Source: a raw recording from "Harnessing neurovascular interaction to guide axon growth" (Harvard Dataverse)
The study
The authors grow microvessels from human brain endothelial cells (hCMEC/D3, unlabelled) and GFP-labelled human brain pericytes in a collagen/hyaluronan hydrogel inside a microfluidic device, and study how vessels and axons interact. No neurons or axons are described in this assay.

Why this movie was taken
It is one of many recordings from a barrier assay. 4-kDa FITC-dextran is perfused through the gel, outside the vessels, with or without thrombin, while several stage positions are imaged. The file name says static, read as grown without flow; no thrombin is named. The paper gives culture day 5; pump rate and perfusion onset are unrecorded. This is a single confocal plane. Grey is 488 nm fluorescence: GFP (bright cells) and dextran (diffuse) share it and cannot be separated by colour. Anything that excludes dye would look dark; a field need not contain a lumen. 72 frames, one per minute: frames 1-60 are 0-59 min, then a pause, and frames 61-72 are 65.4-76.4 min. 0.82 µm per pixel (field about 630 µm). Contrast is fixed, with gamma 0.7; brightness is not comparable between movies. Frames are not registered, so gel or focus drift can shift cells or take them out of the plane.

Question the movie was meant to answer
How does dextran fluorescence change over time in the gel and inside any vessel lumens in this field?

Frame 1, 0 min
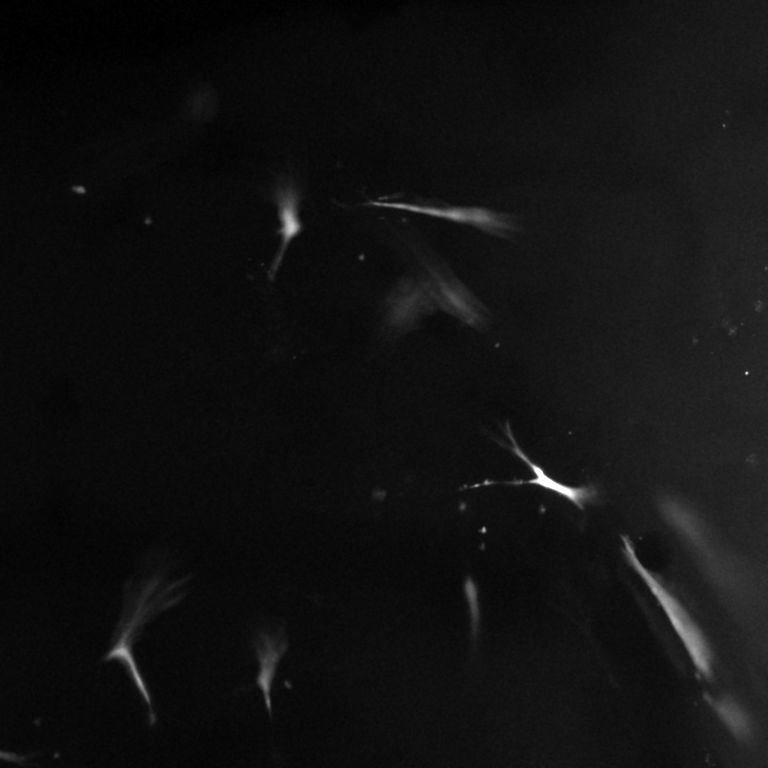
The gel holds two cell types: human brain endothelial cells, which line the microvessels and carry no label, and GFP-expressing pericytes, which in brain tissue wrap capillaries and help stabilise the endothelial barrier. Brain endothelium normally seals its borders with tight junctions, so a 4-kDa dextran supplied from the gel side should spread quickly through the hydrated matrix but enter a sealed lumen only slowly. Thrombin, in other endothelia, opens those junctions through RhoA-driven contraction. The assay therefore asks whether lumens stay darker than the gel around them as dextran arrives.

At this moment the dextran has probably only begun to arrive: the matrix is nearly dark across most of the field, with a faint diffuse haze on one side that suggests a front entering from there. The pericytes are spread and polarised, some spindle-shaped and over 100 µm long, others branched, one with a thin beaded process; several run out of the focal plane. Beside the long spindle pericyte nearest the haze, a rounded region about 30 µm across excludes the signal. It could be a lumen in cross-section, or an unlabelled cell body or gel void; with the endothelium invisible, only its filling behaviour can help decide.

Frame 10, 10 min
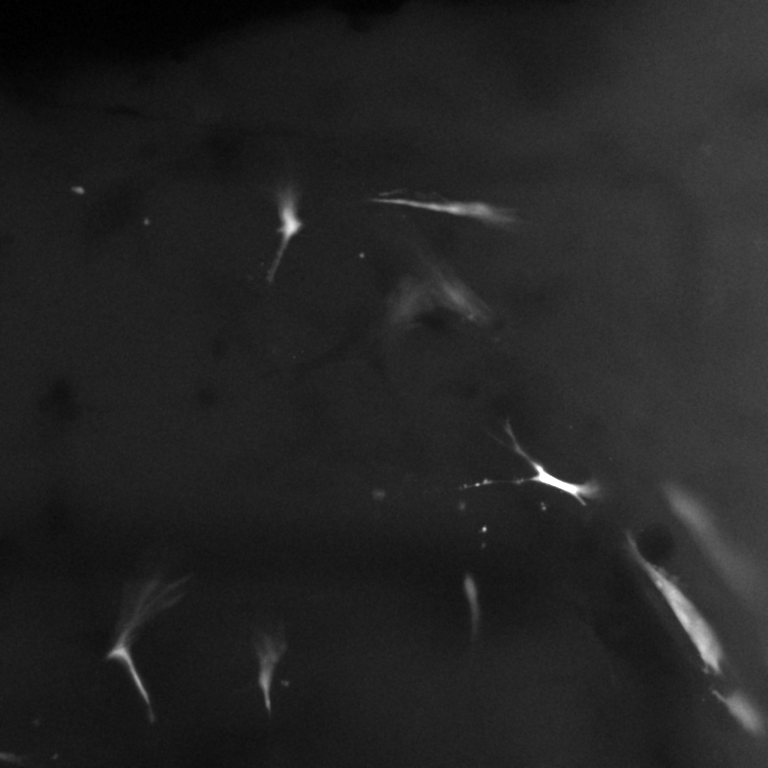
Dextran is now permeating the matrix. Diffuse signal stays highest on the side where the haze began, but it does not advance as one clean front: the far side brightens from the first minutes, severalfold by about 9 min, while the near side hardly changes until about 4 min. With a free diffusion coefficient of roughly 100 µm²/s, a molecule this small should need tens of minutes to cross 600 µm sideways. Some dye therefore probably enters from above or below the plane, or with interstitial flow; out-of-focus light could add to the early rise.

The filling gel now outlines structures that exclude dye: the rounded region beside the spindle pericyte, several smaller patches, a thin branching dark line below the out-of-focus pericyte, and a large sharply bounded zone at one edge. The thin line could be an unlabelled endothelial sprout or narrow vessel, and the patches cell bodies. The large zone could equally be a gel boundary or a vessel. Exclusion this early shows slower entry, not yet a sealed barrier.

The spindle pericyte and its neighbours shift several micrometres together while distant pericytes hold still, so local gel deformation or a focus change is likelier than migration.

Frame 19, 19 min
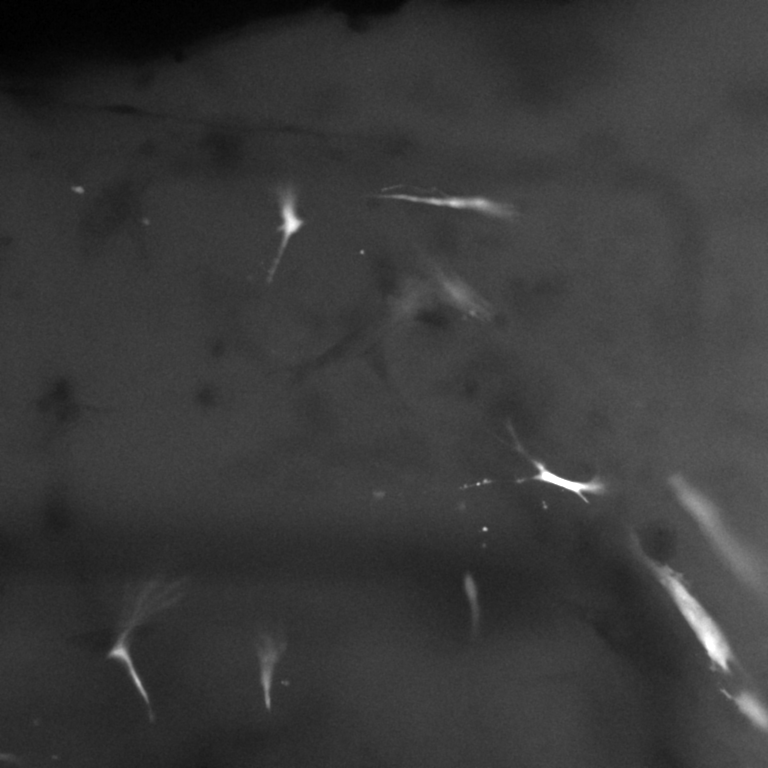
Dextran keeps loading the matrix: the diffuse signal climbs steadily with no sudden step, and the far side is catching up, so the early gradient is flattening as supply and diffusion continue.

The brighter gel now shows an unlabelled cellular network. A thin line with a spindle-shaped swelling runs near the large dark zone, and the central branching structure is clearer; both look like elongated endothelial cells or sprouts, too narrow to show a lumen. A broader dark band, roughly 50 µm wide, crosses the lower field and appears to turn alongside the spindle pericyte. It may be a microvessel with this pericyte on its flank, but its soft edges could equally mean an excluding structure outside the focal plane.

The large edge zone stays nearly black, while the rounded region brightens yet remains darker than its surroundings. Out-of-focus gel light could explain that brightening, so leakage is unproven. The spindle pericyte's upper tip fades as the cell shifts with its neighbours, again favouring gel or focus drift over retraction.

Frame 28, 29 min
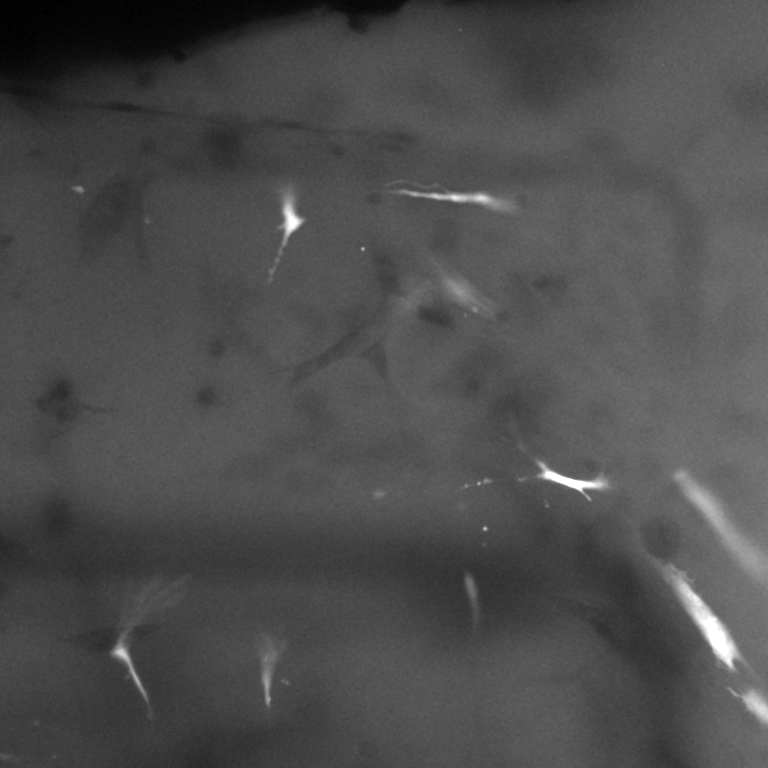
Dextran is still accumulating throughout the matrix without a sudden step. Signal remains somewhat higher on the supply side, so the gel has not equilibrated.

The unlabelled cells are now easier to read as cells. The central structure has a tapered body with a triangular side arm, a flattened dark profile lies against the branched pericyte in the lower field, and the long thin process near the edge zone is sharper. Living membranes normally keep dextran out of the cytoplasm, so these profiles probably reflect cell exclusion rather than lumens. Slight refocusing probably helps, since pericyte processes also change sharpness.

The broad lower band brightens yet stays darker than its flanks, with no filling front along it. A fainter band higher up also turns a corner, so both could be out-of-plane vessels or device shadows. The rounded region has brightened too, but remains distinct. The edge zone stays almost black, indicating a thick excluding structure, either a well-sealed vessel or solid device material. No breach is visible.

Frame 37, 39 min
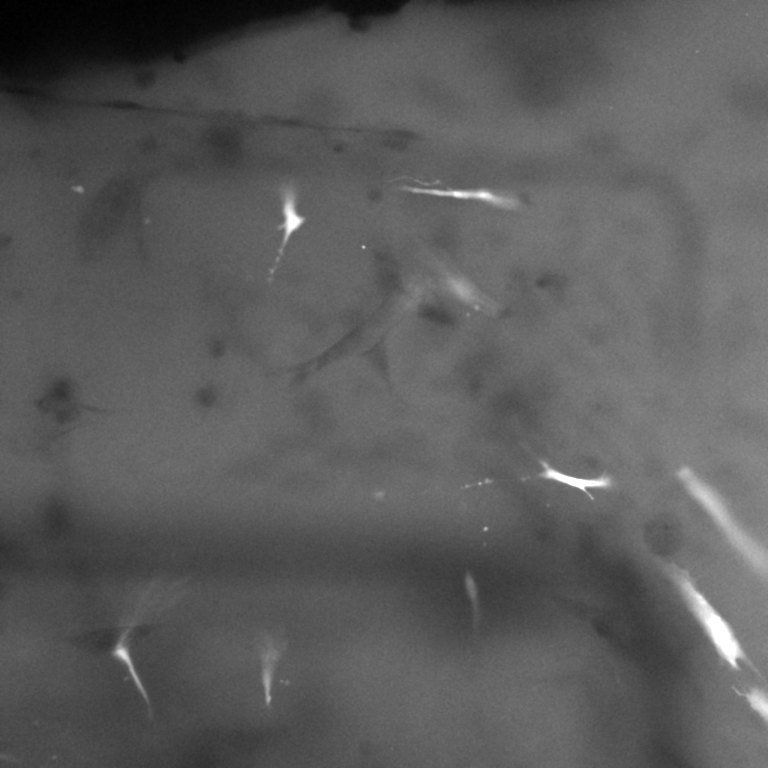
Dextran is still loading the matrix, though uptake has begun to slow: diffuse signal rises gradually across the field without plateau or jump, at about three quarters of its rate in the previous interval, and the supply side remains brighter.

The rounded region by the spindle pericyte brightens with the gel yet keeps a defined, darker outline. Its interior holds a few small darker specks. That texture leans toward an unlabelled rounded cell or cell cluster rather than an open lumen, though focus may contribute.

The branched and spindle pericytes and the rounded region shift by about 2-4 µm toward the supply side, while pericytes on the far side barely move. Slight stretching of the gel by fluid pressure or swelling would carry cells this way. However, an unlabelled cell less than 100 µm from the spindle pericyte moves less than 1 µm, and the branched pericyte's upper arm fades, so tilted cells passing through a shifting focal plane probably account for part of the apparent motion.

The two cornering bands stay dimmer than their flanks with no filling front and do not move with the nearby pericytes, as a shadow from outside the gel would behave. The edge zone stays nearly black. The field shows no breach, but no confirmed lumen either.

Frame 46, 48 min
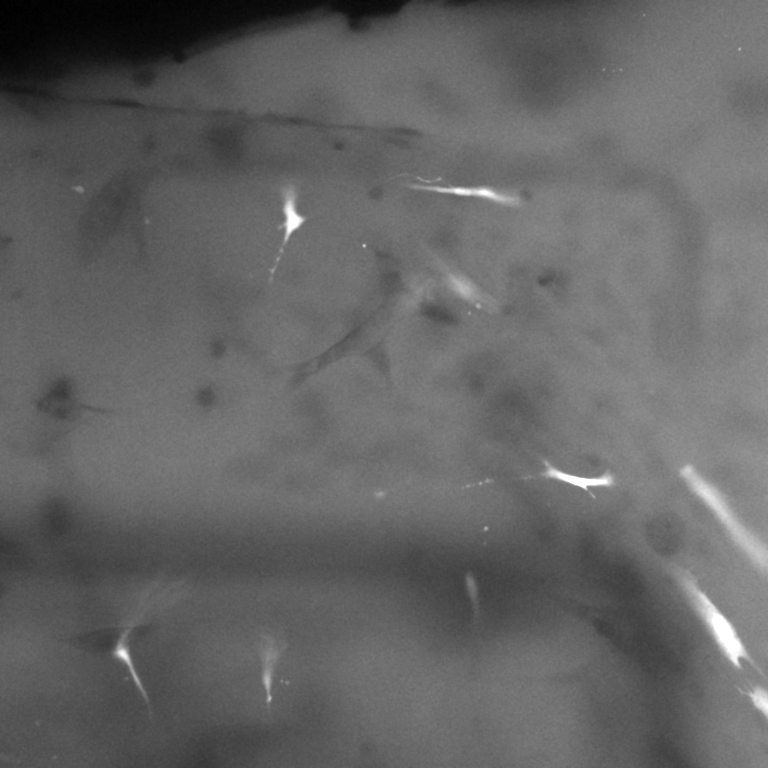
The matrix is still taking up dextran, but more slowly. Diffuse signal rises a little further across the field and remains higher on the supply side, so the gel is not yet uniform.

In the angled arm of the lower band, an unlabelled cell with a tapered body and fine process is now clearer. The band's own edges stay blurred, so the cell probably lies in focus while the band is cast by something above or below it; a cell on an out-of-plane vessel wall remains possible. Neither cornering band shows a filling front.

The edge zone remains nearly black. In other work, hCMEC/D3 layers pass 4-kDa dextran at about 7 µm per minute (PMC3623852), enough to fill a lumen tens of micrometres wide within minutes. This leans toward solid device material or another impermeable region, though an unusually tight lumen cannot be excluded.

The upper horizontal pericyte's body shifts by only 2-3 µm, but its thin tail, on the side away from the dye supply, fades back by about 6 µm while the opposite tip holds; the compact pericyte nearby hardly moves. A tail tilting out of the focal plane probably explains this, but slow retraction would look the same.

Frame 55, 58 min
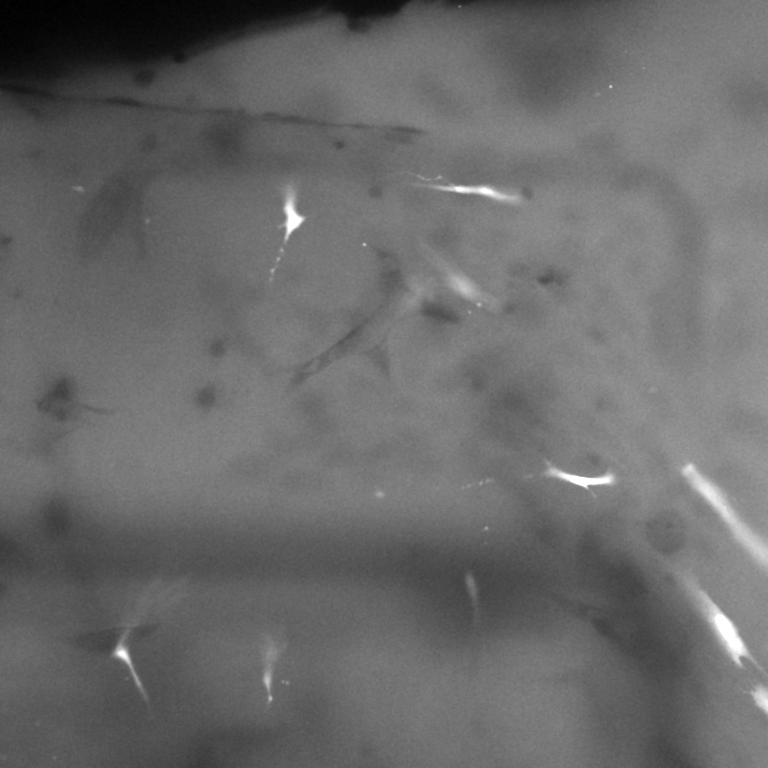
The matrix is probably nearing a balance between dextran supply and diffusive spread: diffuse signal rises by only about 8% in this interval, with no step, and a weak gradient toward the supply side remains. The two cornering bands keep their contrast with the surrounding gel and show no filling front, so nothing here indicates a sudden barrier opening, though out-of-plane shadows would behave the same way.

The unlabelled central cell keeps its tapered body and side arm and still excludes dye, which fits intact membranes. The rounded region has stopped gaining on the gel around it and stays about a quarter dimmer, again more like a cell or cluster than a filling lumen. The edge zone remains nearly black after almost an hour, which still leans toward impermeable material.

Most pericytes keep their shapes, and those nearer the supply side shift by only about 1-2 µm. The exception is the upper horizontal pericyte, whose visible length drops by about 13 µm as its thin tail fades. The tail dims as it disappears while the body stays put, which fits tilt out of focus, but retraction of this one process cannot be excluded. The spindle pericyte's upper end softens too, probably for the same reason.

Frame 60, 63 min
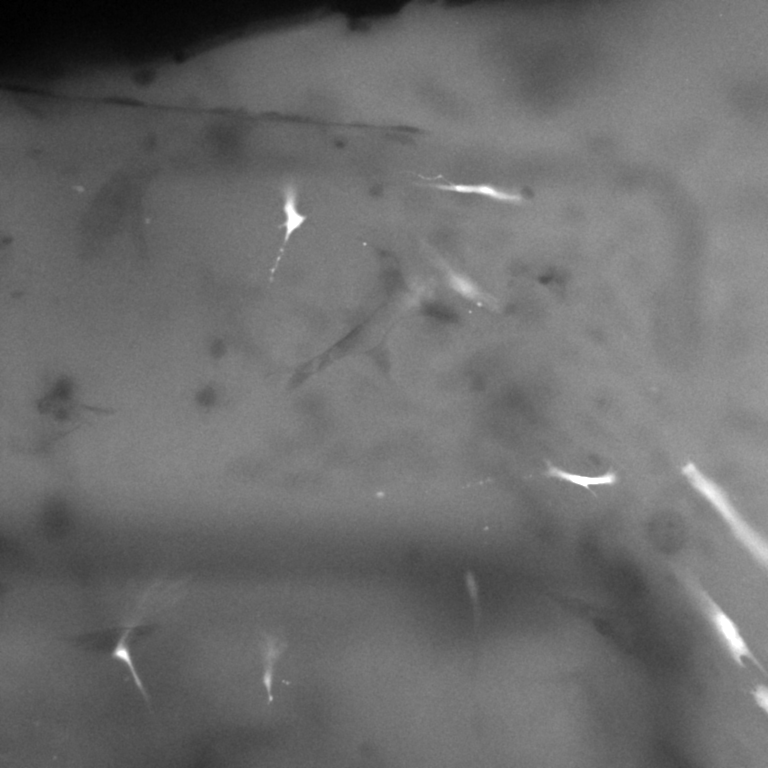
The matrix is close to a steady state but not there yet: diffuse signal climbs by about 4% over these five minutes, at the same slow rate as before, and the supply side stays slightly brighter. The remaining gradient could reflect continuing one-sided supply, or uneven illumination.

With the gel rising this slowly, a leaky lumen should now catch up and lose contrast. Neither cornering band does so, and the edge zone stays nearly black. That argues against fast filling, but out-of-plane shadows or solid device material would persist just as well, so a tight endothelial barrier is still not shown.

The central unlabelled cell still excludes dye, and the rounded body persists, consistent with intact cells. The pericytes hold their positions to within about 1-2 µm. The upper horizontal one loses another 1-3 µm from its fading tail while its body stays still, so focus change again explains this at least as well as contraction.

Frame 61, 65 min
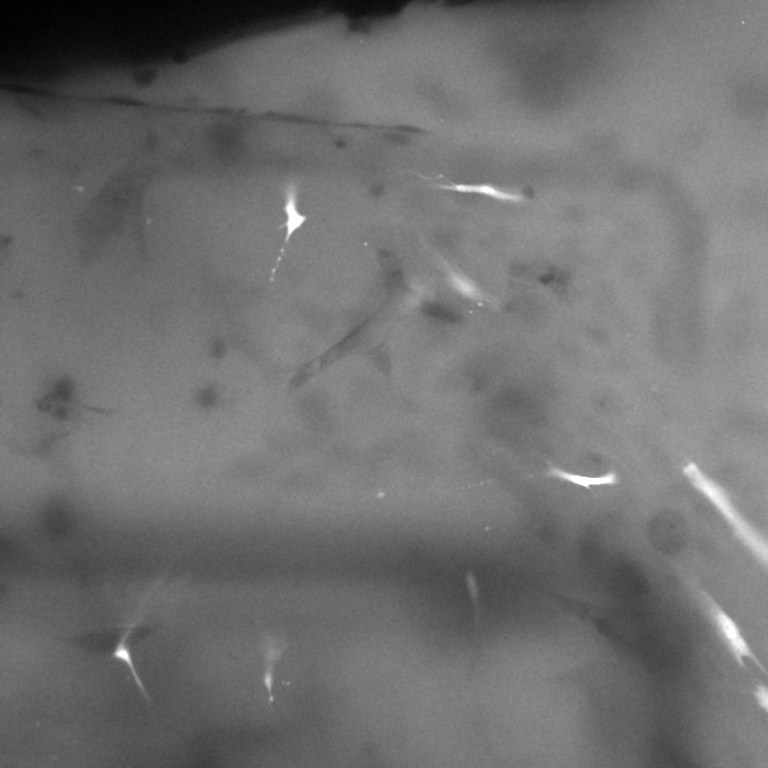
The gel took up a little more dextran while recording was paused. About 6.4 min separate this view from the last, and matrix signal is about 5% higher, just what the preceding slow rise predicts. The supply therefore seems to have continued through the pause, with no sudden influx. The cornering bands keep their contrast and the edge zone stays nearly black, so there is no sign of rapid lumen filling.

The focal plane has probably shifted slightly through the gel. The central unlabelled cell's upper arm sharpens, while fine processes of the upper horizontal and branched pericytes fade as their bodies keep their shape, so process retraction is unlikely. The rounded body looks as before, still about a quarter dimmer than its surroundings; a single rounded cell or a dye-poor cavity remains possible. Cells and fixed features alike are displaced sideways by about half a micrometre to a micrometre, as expected from slight repositioning of the sample, and no contraction is visible.

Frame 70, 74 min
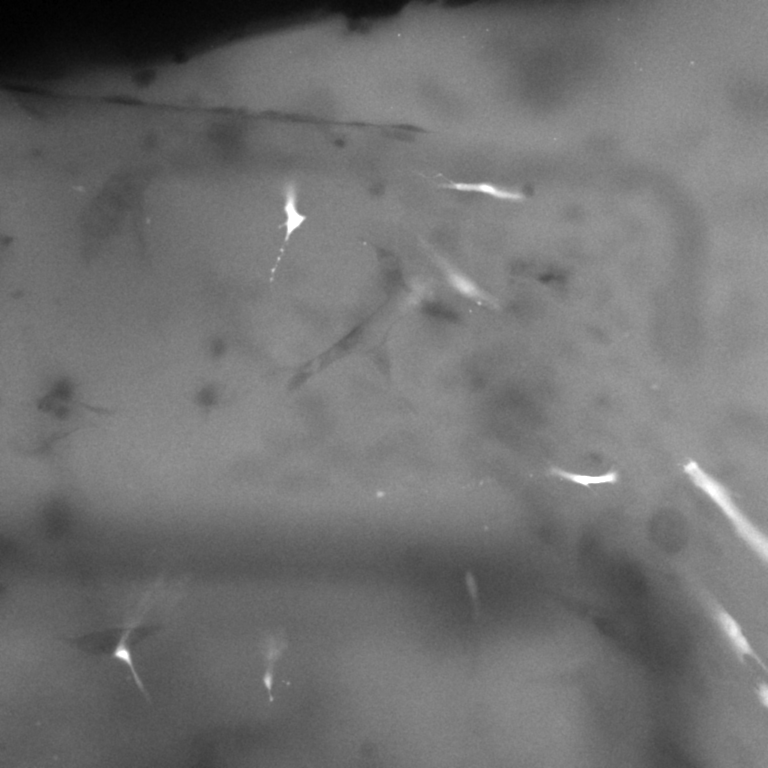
The gel-dextran system has reached its plateau: matrix signal gains only about 2% in nine minutes. The supply side has stopped rising while the middle and far side still creep up, so the weak gradient is evening out. Neither cornering band fills and the edge zone remains nearly black, so nothing suggests barrier opening, but no sealed lumen is confirmed either.

The cells show no convincing shape change of their own. The spindle pericyte's lower part and the branched pericyte's long thin process look softer, while the flattened unlabelled cell in the lower field and the fine strands linking the central cell to its side arm look clearer. Such opposite changes fit slight focus drift, not retraction or sprouting. The rounded body keeps its outline and stays dimmer than the gel without filling, so cell and dye-poor cavity both remain possible.

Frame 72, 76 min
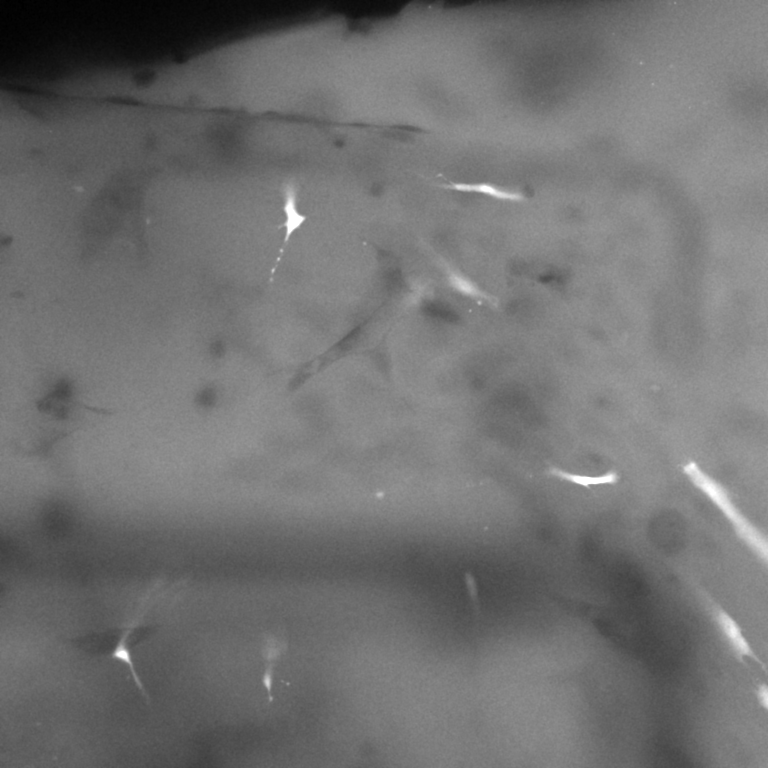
The gel-dextran system ends the recording at its plateau: matrix signal holds steady over these last two minutes, its weak gradient persists, and neither cornering band fills. The edge zone is still nearly black.

No cell changes in this short interval. Beside the short curved pericyte, a small, unlabelled rounded profile still lies in its concave side with the same contrast. The pericyte may be curving around a neighbouring cell, possibly endothelial, but contact cannot be confirmed in one plane. The central unlabelled cell is likewise unchanged and still excludes dye.

Over the whole movie, dextran loaded the matrix gradually and levelled off after about an hour, while unlabelled cells kept excluding it. No pericyte rounded up, but the upper horizontal one ended with roughly 40% less visible length, and focal drift cannot be told from retraction in one plane. No sudden barrier opening appeared, but without a confirmed lumen, this field cannot measure endothelial permeability.

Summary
Dextran supplied through the gel enters a matrix containing GFP-labelled pericytes and unlabelled cells, probably endothelial. Times here follow the recording schedule; the mid-movie frame labels run up to about four minutes later. At 0 min the matrix is nearly dark, with a weak haze on one side. The far side brightens from the first minutes, before a lateral front could have crossed, so some dye probably also spreads from other depths or with flow. Loading is fastest from about 9 to 27 min, then slows progressively; it continues at a slow rate through the pause (59–65.4 min) and is close to a plateau from 65 to 76 min, with a weak gradient remaining.

As the gel fills, unlabelled cells appear as dark profiles, probably because intact membranes keep dextran out. Two dim, cornering bands brighten only in proportion to the gel: from about 10 min on, the fainter stays near 0.9 and the broader near 0.7 of its flanks. The edge zone stays nearly black. None shows a filling front.

Pericytes near the supply side appear displaced by up to about 30 µm by the end, mostly in the first half hour, while those on the far side move about 6 µm or less. A nearby unlabelled cell and the upper cornering band hardly move, and some cells sharpen while others fade. Oblique cells passing through a shifting focal plane and local gel deformation probably explain much of this, but some retraction cannot be excluded.

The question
This movie answers the question partly. For the gel, the answer is clear: fluorescence rises gradually, with ever smaller gains after about half an hour, then changes little (65 to 76 min). The plateau is relative, because no calibration converts this signal to dextran concentration.

For lumens, there is no clear answer. No structure has a demonstrable endothelial wall around a cavity. The bands never catch up with the gel, and the fainter one has its full relative contrast from the first frame and stays fixed while neighbouring pericytes shift. Both fit an out-of-plane shadow better than a slowly filling vessel. The rounded region gains on the gel until about 45 min, then stays about a quarter dimmer, like an excluding cell body seen through out-of-focus light. The edge zone could be a tight lumen or, more likely, impermeable material: hCMEC/D3 layers elsewhere pass 4-kDa dextran at about 7 µm per minute (PMC3623852), which should have filled most lumens. I see no abrupt breach, but permeability and any thrombin effect cannot be judged from this field.

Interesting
1. The upper horizontal pericyte loses about 40% of its visible length (roughly 110 to 67 µm), steadily from about 10 min and only from its thin tail, while the nearby compact pericyte hardly moves. This could be slow retraction, but tilt through the plane is at least as likely. Confidence in retraction is low; registered z-stacks with a contractility inhibitor would test it.

2. Some pericytes lie against unlabelled profiles: one overlaps a flattened cell (27–76 min), and another curves beside a rounded profile that keeps the same contrast over the same period. These may be early pericyte–endothelial contacts. Apposition is moderately certain, contact and identity are not; three-dimensional imaging with CD31 and N-cadherin staining would help.

3. A thin chain of unlabelled, elongated profiles runs beside the edge zone (27–76 min). In another field of the same static experiment, cells line a sharp gel face against the dextran channel, so these could be cells guided by a stiff or confined interface, or a sprout. Its persistence is certain, its cause speculative. Endothelial labelling and fibre imaging, with gel boundaries of different stiffness, could separate these.

